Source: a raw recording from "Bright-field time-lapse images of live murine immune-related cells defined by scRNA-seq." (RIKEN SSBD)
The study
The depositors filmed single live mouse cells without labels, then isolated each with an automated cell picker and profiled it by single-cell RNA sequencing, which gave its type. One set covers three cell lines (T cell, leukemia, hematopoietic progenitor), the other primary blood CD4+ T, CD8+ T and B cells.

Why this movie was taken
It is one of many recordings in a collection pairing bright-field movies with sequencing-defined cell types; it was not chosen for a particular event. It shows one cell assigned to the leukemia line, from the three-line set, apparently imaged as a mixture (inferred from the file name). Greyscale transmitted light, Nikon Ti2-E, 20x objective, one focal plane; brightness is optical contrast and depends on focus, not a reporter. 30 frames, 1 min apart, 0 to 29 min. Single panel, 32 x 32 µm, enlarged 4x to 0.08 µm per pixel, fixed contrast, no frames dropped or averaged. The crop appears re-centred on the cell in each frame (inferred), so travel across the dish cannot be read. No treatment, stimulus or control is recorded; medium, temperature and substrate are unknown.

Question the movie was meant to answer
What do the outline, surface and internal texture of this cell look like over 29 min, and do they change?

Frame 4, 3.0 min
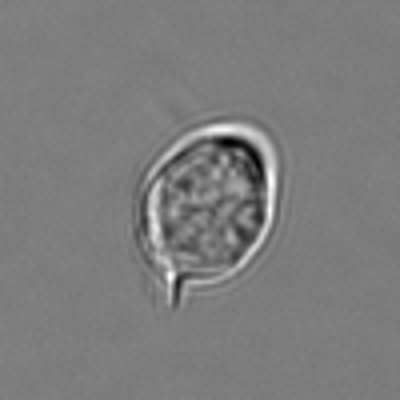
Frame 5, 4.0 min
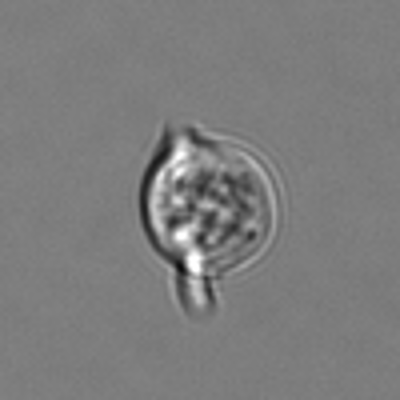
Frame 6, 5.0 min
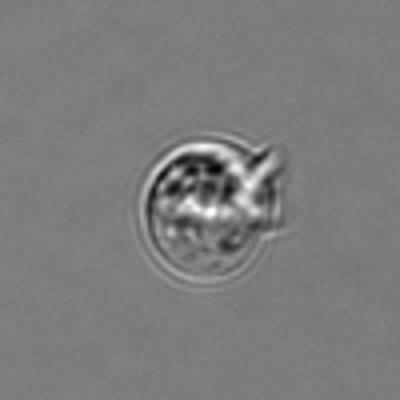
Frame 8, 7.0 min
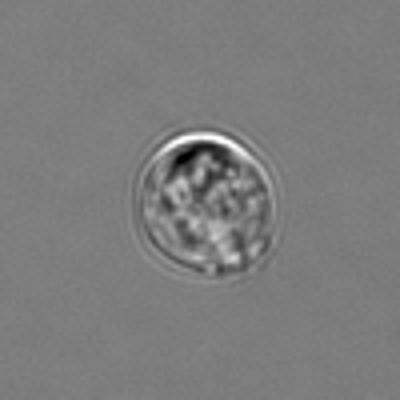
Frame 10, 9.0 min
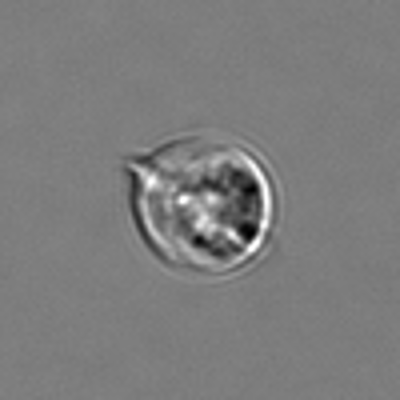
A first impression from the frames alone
The cell re-forms its tail toward the same side of the dish in every elongated episode. Seen: each time the cell takes a tailed, stretched shape (2-3, 14, 20-23 min), the tail lies in the same broad sector of the dish, within roughly 45 degrees of one direction by eye. The tuft or process at 8, 10, 11, 15 and 16 min falls in much the same half. Exceptions are a ridge or point at 0 and 9 min, the stub at 12 min and the later processes at 25-29 min. Random rolling should scatter tail direction. The summary said no lasting axis is shown, yet an axis that is lost on rounding and restored toward the same side would look like this. Inference: the cell may keep a directional memory or follow a cue, or gentle flow may trail the spare membrane downstream. The neighbour appears from the side opposite the tail at 22 min, which fits movement away from the tail but does not prove it.

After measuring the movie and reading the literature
Leukemia cell's spike mostly points outward
In one leukemia cell filmed for 29 minutes, a pointed process appeared mostly toward one side of the dish and, in 20 of the 23 frames where it could be seen, lay on the side toward which the cell had shifted from its usual spot; the cell kept coming back and ended about 1 micrometre from where it began.

Tests that came out against the reading or could not be run come first. In the seven elongated frames, the step into the frame is toward the process in only 4 (p = 0.17). In frames 5, 21 and 24 the process trailed a step of 2-4 um. The bias of my cell centre toward the process was not measured. No second tailed cell on the same plate was available to separate flow or a cue from the cell's own polarity.

The direction bias the first reader saw exists but is modest. Over 23 frames with a visible process the mean is straight down, R = 0.50; a random walk with the cell's own angle steps does this in about 3% of runs. Up to frame 24, 16 of 19 lie in the same half; afterwards 3 of 4 do not. The elongated episodes agree, but there are three, chosen after looking.

The record warned that travel cannot be read. It can: a faint fixed background texture gives crop shifts that close with zero residual over 131 frame pairs, and debris in another movie stays fixed in that frame. The neighbour stayed within about 1.5 um over frames 24-26, against steady flow.

The cell covers about 66 um and ends 1.3 um from its start, in excursions smaller than random steps give. In 20 of 23 process frames the process lies on the outward side, by 1.4 um on average, more than any of 29 time-shifted pairings. The preceding step is toward it in 16 of 22 and the next is away in 16 of 22, both following from the offset itself.

Re-centring cannot produce the offset, since the background fixes position. Choice of cell centre could: a lean of about 0.7 um would account for both step means, and 1 um would erase the offset outside frames 22-24. It would not explain the step of about 6 um along the process between frames 22 and 23, or the return by frame 26. Single-plane imaging and 1 min sampling can hide processes and turns.

A second leukemia-line cell, plate4_76, travels about 106 um over a dish whose debris stays put, tufts forward in 28 of 29 steps, though shuffling its steps already gives a mean cos of 0.66 against 0.78. It does not return to one spot.

I therefore favour, at about 60%, a front-type process that leads outward and may trail on recoil. Front identity, force and the reason for return are untested. The nearest paper opened, PMC7877599, describes pseudopod and polarity memory of seconds to minutes; nothing here requires more. What remains new is one cell's one-sided processes without net travel, and the recovery of dish-frame movement from re-centred crops.

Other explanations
1. Trailing tail, cell moving away from it: about 20%. For: trailing in frames 5, 21 and 24; following step away in 16 of 22. Against: outward offset in 20 of 23, preceding step toward in 16 of 22.
2. Centring bias: about 15% for the average effect. A body centre pulled toward the process would give positive offset, positive step before and negative step after, the pattern seen; about 0.7 um would account for both step means. I did not measure the bias. It cannot produce the frame 22-23 step of about 6 um, or the 3.0 um step into frame 4 and 4.2 um return.
3. Flow: about 5%. Against: neighbour within about 1.5 um in the dish frame over frames 24-26 while the target moved about 7 um between frames 24 and 25; same-plate cell net 0.2 um. The neighbour's frame 23 fit, from a sliver at the edge, is about 3 um off. It is absent in frames 22 and 27 where it should be in view, so it moves on its own. Brief flow at other times is not excluded.
4. Directional memory through rounding, or a cue: about 15% beyond ordinary persistence. For: same sector after frames without a clear process. Against: three episodes, p 0.02-0.04 after looking, lost by frame 25, exceptions at frames 6, 10 and 13, no gradient recorded.
5. Chance clustering: about 25% for the direction bias.
6. Stage jitter: minor. Same-plate steps 0.7 um against 2.3 um; step correlation 0.26.
Percentages are not exclusive.

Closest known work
Nearest opened: PMC7877599 (passages): amoeboid cells including neutrophils keep a short memory of pseudopod position (~20 s) and a ~2 min memory of polarity axis. Same: new protrusions favour the old front. Differs: mainly Dictyostelium, migrating, finer sampling. Left as new: only that one leukemia-line cell shows one-sided processes with no net travel.
PMC7010256 (opened, passages): 10-38% of cultured human CLL cells polarize spontaneously, with leading edge and uropod; polarized cells are more motile. Differs: no direction tracking in the passages read.
PMC10553818 (opened, passages): HL-60 cells keep a polarity axis without stimulation; a local inhibitor destabilises the front. It cites Prentice-Mott 2016 (PMC4747767, directional memory from cytoskeletal asymmetries), by title the nearest match, which could not be opened: a lead only.
PMC3212573 (abstract only): one pseudopod cycle serves walking, gliding or swimming. Relevant to protrusion without advance; differs in organism.

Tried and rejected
- Automatic angle failed in frames 14, 20, 24 and 26 (bulges, blob, neighbour); used only as a cross-check, with and without failures. In plate4_76 it often picked the particle, so manual angles were used.
- Rayleigh tests ignore frame correlation (p = 0.0035 for all frames); replaced by walk null and circular shifts.
- Steps as an effect independent of offset: removed.
- Elongated frames alone: step tests null.
- plate4_76 position offset along tufts: -6.5 um, p = 0.17, uninformative for a travelling cell.
- plate4_76 global fit broke at weak links; lag-1 shifts from a check used, peaks as low as 9.5 against 4.9.
- plate4_71 background tracking failed; plate14_39 had only 10 accepted lag-1 links.
- Not run: the centring-bias calibration, same-plate tail comparison (no tailed cell), blind annotation, finer sampling. plate1_48 was refused at the limit.

